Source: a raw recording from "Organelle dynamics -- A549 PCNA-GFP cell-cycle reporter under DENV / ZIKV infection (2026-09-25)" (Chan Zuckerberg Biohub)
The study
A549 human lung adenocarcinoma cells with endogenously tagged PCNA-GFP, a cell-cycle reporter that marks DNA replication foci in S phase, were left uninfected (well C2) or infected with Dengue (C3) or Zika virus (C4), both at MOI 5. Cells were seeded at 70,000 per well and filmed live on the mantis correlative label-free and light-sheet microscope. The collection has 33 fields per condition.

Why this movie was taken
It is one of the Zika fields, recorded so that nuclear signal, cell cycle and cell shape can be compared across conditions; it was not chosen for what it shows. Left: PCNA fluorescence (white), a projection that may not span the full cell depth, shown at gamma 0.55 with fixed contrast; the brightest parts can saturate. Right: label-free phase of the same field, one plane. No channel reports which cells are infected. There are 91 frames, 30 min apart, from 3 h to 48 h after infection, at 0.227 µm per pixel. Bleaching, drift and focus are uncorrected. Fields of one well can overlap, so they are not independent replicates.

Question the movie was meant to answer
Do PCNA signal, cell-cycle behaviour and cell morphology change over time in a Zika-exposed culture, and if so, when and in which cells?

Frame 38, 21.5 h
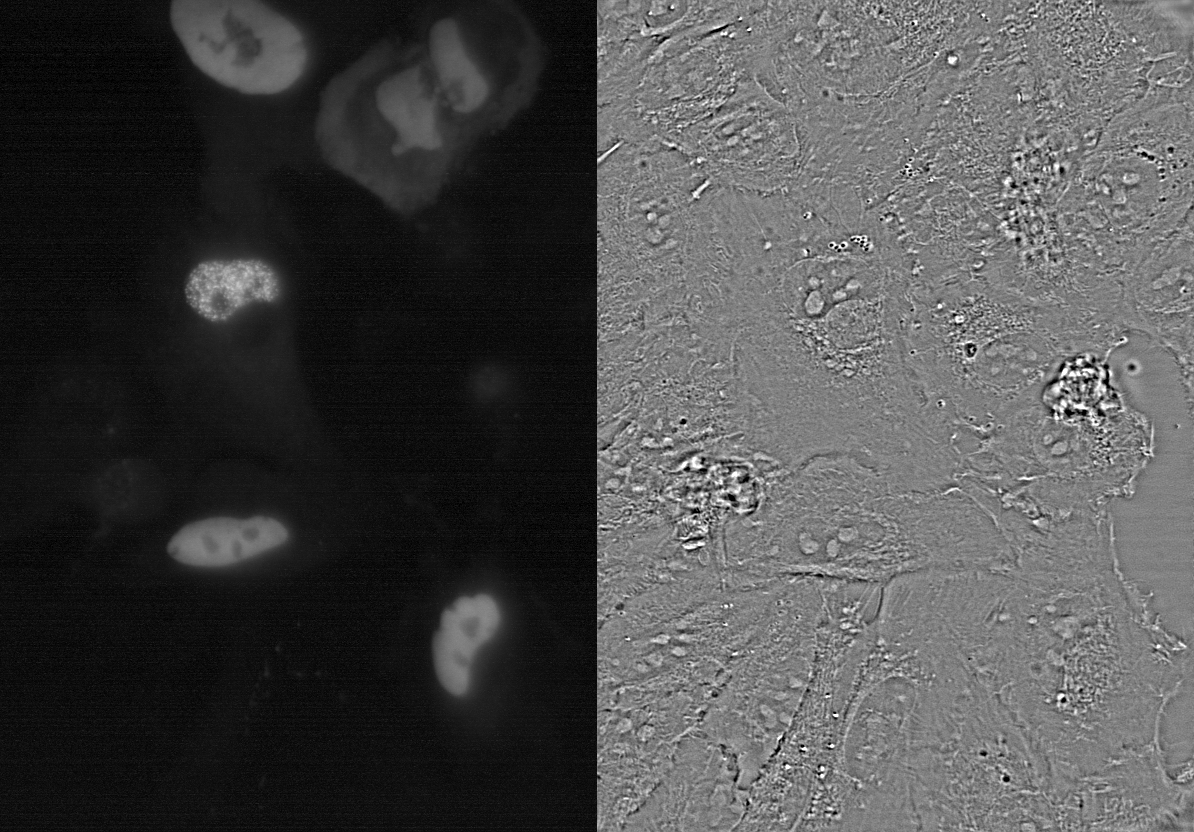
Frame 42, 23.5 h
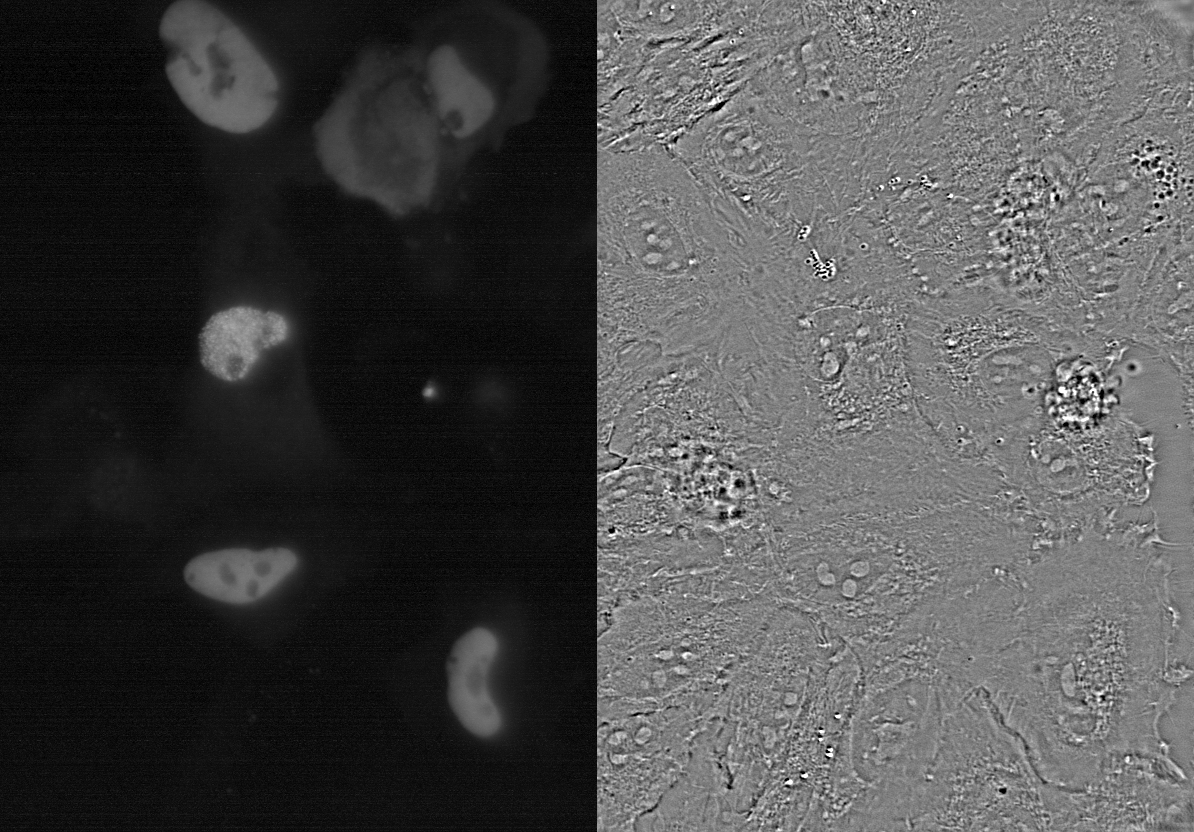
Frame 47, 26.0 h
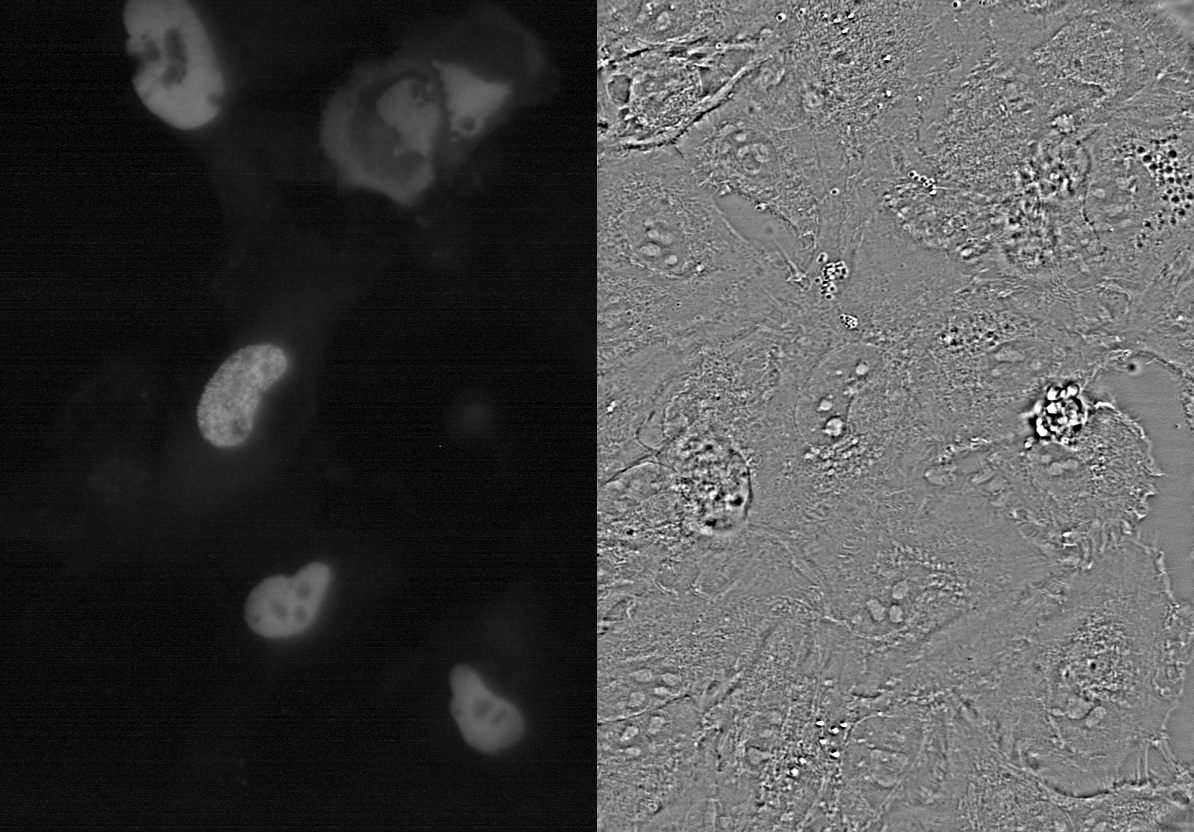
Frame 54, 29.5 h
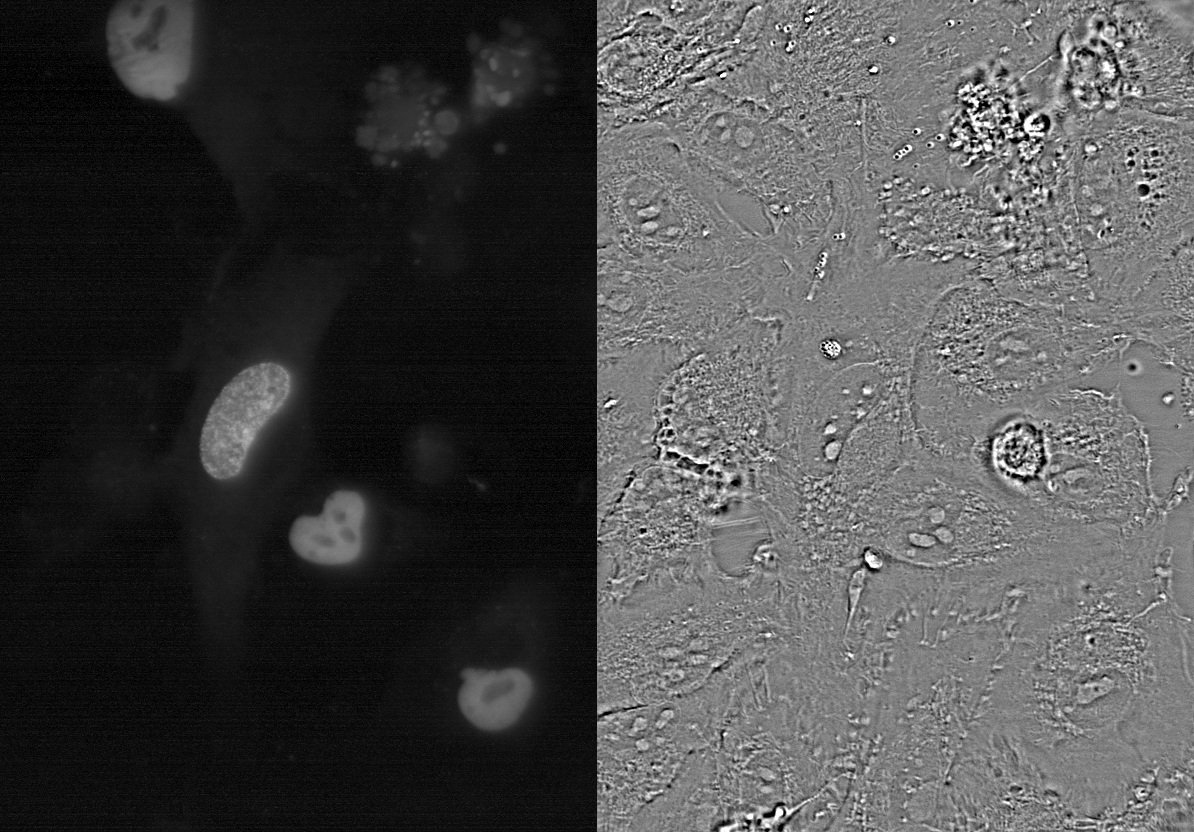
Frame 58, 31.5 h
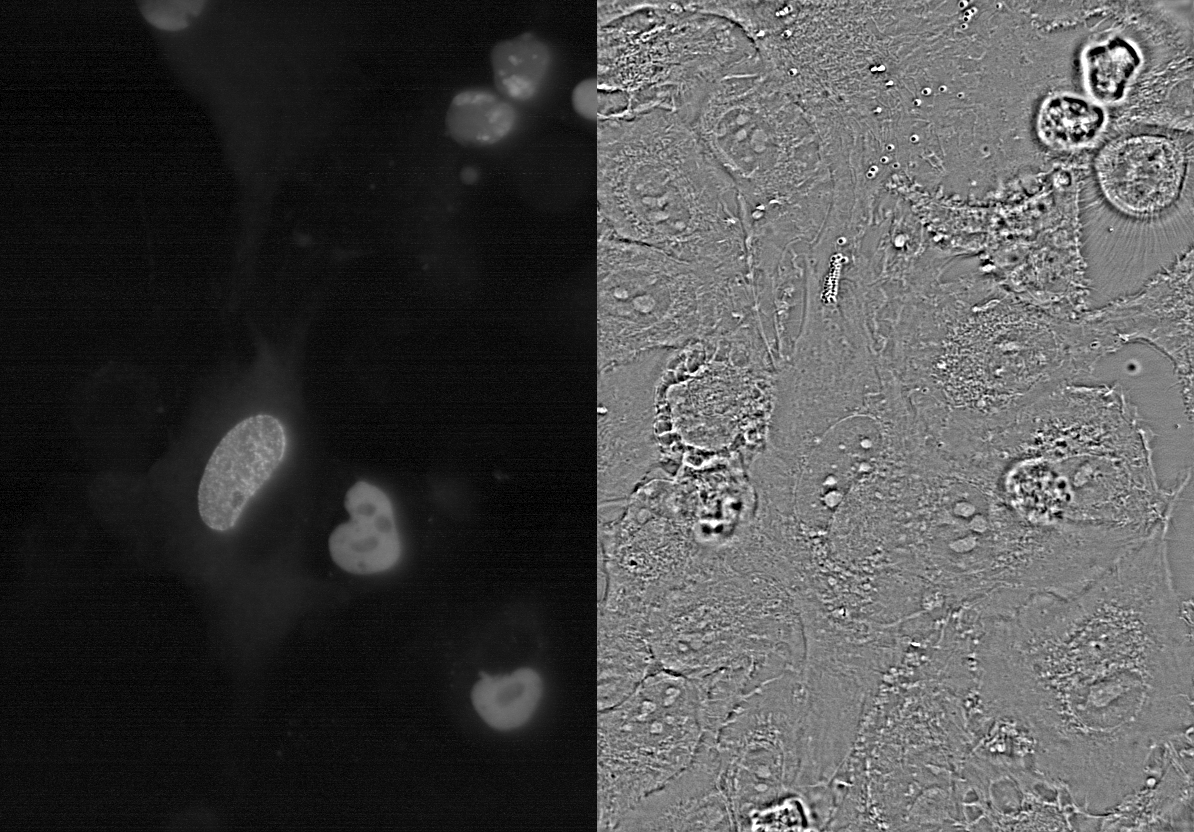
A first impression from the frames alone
Nuclear PCNA confinement is lost and then regained in a flat interphase cell, followed by death. Frames: nuclear PCNA is confined at 21 h, begins to dim at 21.5 h and spreads into the cytoplasm by 22 h. It stays diffuse to 24 h, returns to a lobed nucleus by 24.5–28.5 h, and the cell collapses at 29 h. The cell stays flat, so mitotic envelope breakdown is unlikely. Known: interphase nuclear rupture lets nuclear proteins escape and is repaired by BAF and ESCRT-III; flavivirus proteases can damage nuclear pores. Inference: rupture and repair of a malformed nucleus, or a temporary import failure. Recovery over several hours with no visible herniation leaves both open.

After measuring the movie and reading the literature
A Zika-culture nucleus leaks, partly recovers, cell dies
In one flat, non-dividing cell of a Zika-exposed culture, a misshapen nucleus let its PCNA spill into the rest of the cell within about an hour, stayed mixed for about three hours, partly took the protein back, and the cell then died.

What cannot be tested comes first. No channel marks infection, the envelope, repair proteins or a second nuclear protein, and frames are 30 min apart. So neither rupture nor a Zika cause is demonstrated, and the count is one cell, one event, in 1 of 6 movies (1 of 146 reviewed drops).

What is seen is clear. Two adjoining, probably sister, cells appear from a division at about 15 h. One has a lobed nucleus with a thin tail, and small PCNA-positive beads lie between the pair. From 19 to 20.5 h its nuclear PCNA is 4.8 times the thin cytoplasmic rim. The ratio is 2.5 at 21.5 h, 0.9 at 22 h, 0.74 at 22.5 h, and below 1 through 24.5 h. Cytoplasmic signal doubles in two separate regions, whole-cell signal is 1040, 1014 and 1038 over the three frames of the fall, and the touching nucleus stays near 131. The lobed outline remains and the cell stays flat, so this is not mitosis. PCNA then returns to the same outline, half recovered at about 25.5 h, but the ratio reaches only about 2. The neighbour dies at 27.5 h and this cell at 29 h.

Could the projection have made this? It may not span the cell, so a nucleus leaving focus would dim. That would not double the cytoplasm at constant total, so it is unlikely for the fall. The recovery is less secure: the total dips 16% at 23 h against about 10% in the neighbour, it ends 14-18% low as the mask shrinks, and falling rim signal contributes to the ratio's rise.

The best account is transient rupture of a malformed nucleus, about 70%. Known ruptures recover with fast and slow kinetics, the slow half-time being 67 +/- 43 min in lamin-deficient cells, and are typically repaired in minutes. This case is slower and begins gradually, which counts against one brief hole and for pore or import failure, the main rival: nucleoporin changes are reported in Zika infection. Recovery in one of two touching cells argues against protease damage but does not exclude it.

The same screen found no second case in two Zika, one Dengue or two uninfected fields. One against zero supports no rate difference, and with one positive control the screen's sensitivity is unknown. A Zika candidate proved to be mitosis.

The dataset has no paper. The nearest opened paper is PMC4962089. What is left as new is one slow, incomplete example in a Zika-exposed culture. An import reporter with repair and infection markers, counted per nucleus-hour in every well, would decide it.

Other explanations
1. Pore or import failure, possibly by viral protease (about 21%). For: altered TPR, Nup153 and Nup98 are reported in ZIKV infection, with NS2B3 cleavage of nucleoporins; graded onset, slow partial return. Against: affected one of two touching cells; recovery is unexpected after protein cleavage. Untested: one PCNA marker cannot separate it from rupture.
2. Early death permeabilisation (about 6%). For: this cell dies 7 h later and signal stays about 15-18% low late on. Against: substantial return precedes collapse; dying nuclei here shrink, brighten or fragment.
3. Abortive mitosis (about 2%). For: mitosis also releases PCNA. Against: no rounding, persistent lobed outline, about 6 h after division; mitoses seen here round up.
4. Focus, overlay, projection, bleaching or illumination artefact (about 1%). Against: total within 3% across frames 37-39, two cytoplasmic ROIs double while the nucleus halves, adjacent nucleus flat.
5. Loss of replication foci at end of S phase: negligible, because PCNA then stays nuclear.

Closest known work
Nearest: PMC4962089 (opened). Spontaneous interphase nuclear ruptures in lamin A/C-knockout MEFs; an NLS reporter falls and recovers, mean half-time 54 +/- 44 min with fast and slow classes. Same: reversible nuclear loss in interphase. Differs: lamin-deficient, no virus, two markers, many events. Left as new: one slow, incomplete example with endogenous PCNA in a Zika-exposed A549 culture, ending in death.
PMC10933478 (opened): ruptures in human cancer cells, typically repaired within minutes; proteins without sorting signals can stay misplaced for hours. Differs in reporter and in the long mixing here.
PMC7354628 (opened): DENV/ZIKV protease alters nucleoporins; cites kidney-shaped nuclei and NS3-lamin association. Passages read use immunofluorescence and show no live reversible leak.
PMC13517270 (opened, keywords only): ZIKV NS3 and juxtanuclear replication compartment; the envelope and deformation words matched nothing in its main text.
PMC7381349 (opened): ZIKV organelle remodelling; no rupture in passages read.
Not opened (abstracts only): PMC8657813 (BROX/ESCRT, transient interphase ruptures), PMC12715200 (LRRC59), PMC8928808 (curvature favours rupture). No hit reported live reversible nuclear leakage in flavivirus infection, a limited search of open titles and abstracts.

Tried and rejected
A first nuclear screen returned no output and was replaced by a half-resolution drop screen. A candidate in field_C_4_0398 (frame 51) looked like leakage but rounds up and divides; its daughters then stay PCNA-diffuse and one blebs: mitosis, not interphase loss. Focus, illumination and overlay were rejected by the total and the neighbour. Phase did not resolve the envelope or a rupture site. The dark juxtanuclear zone was not identified.

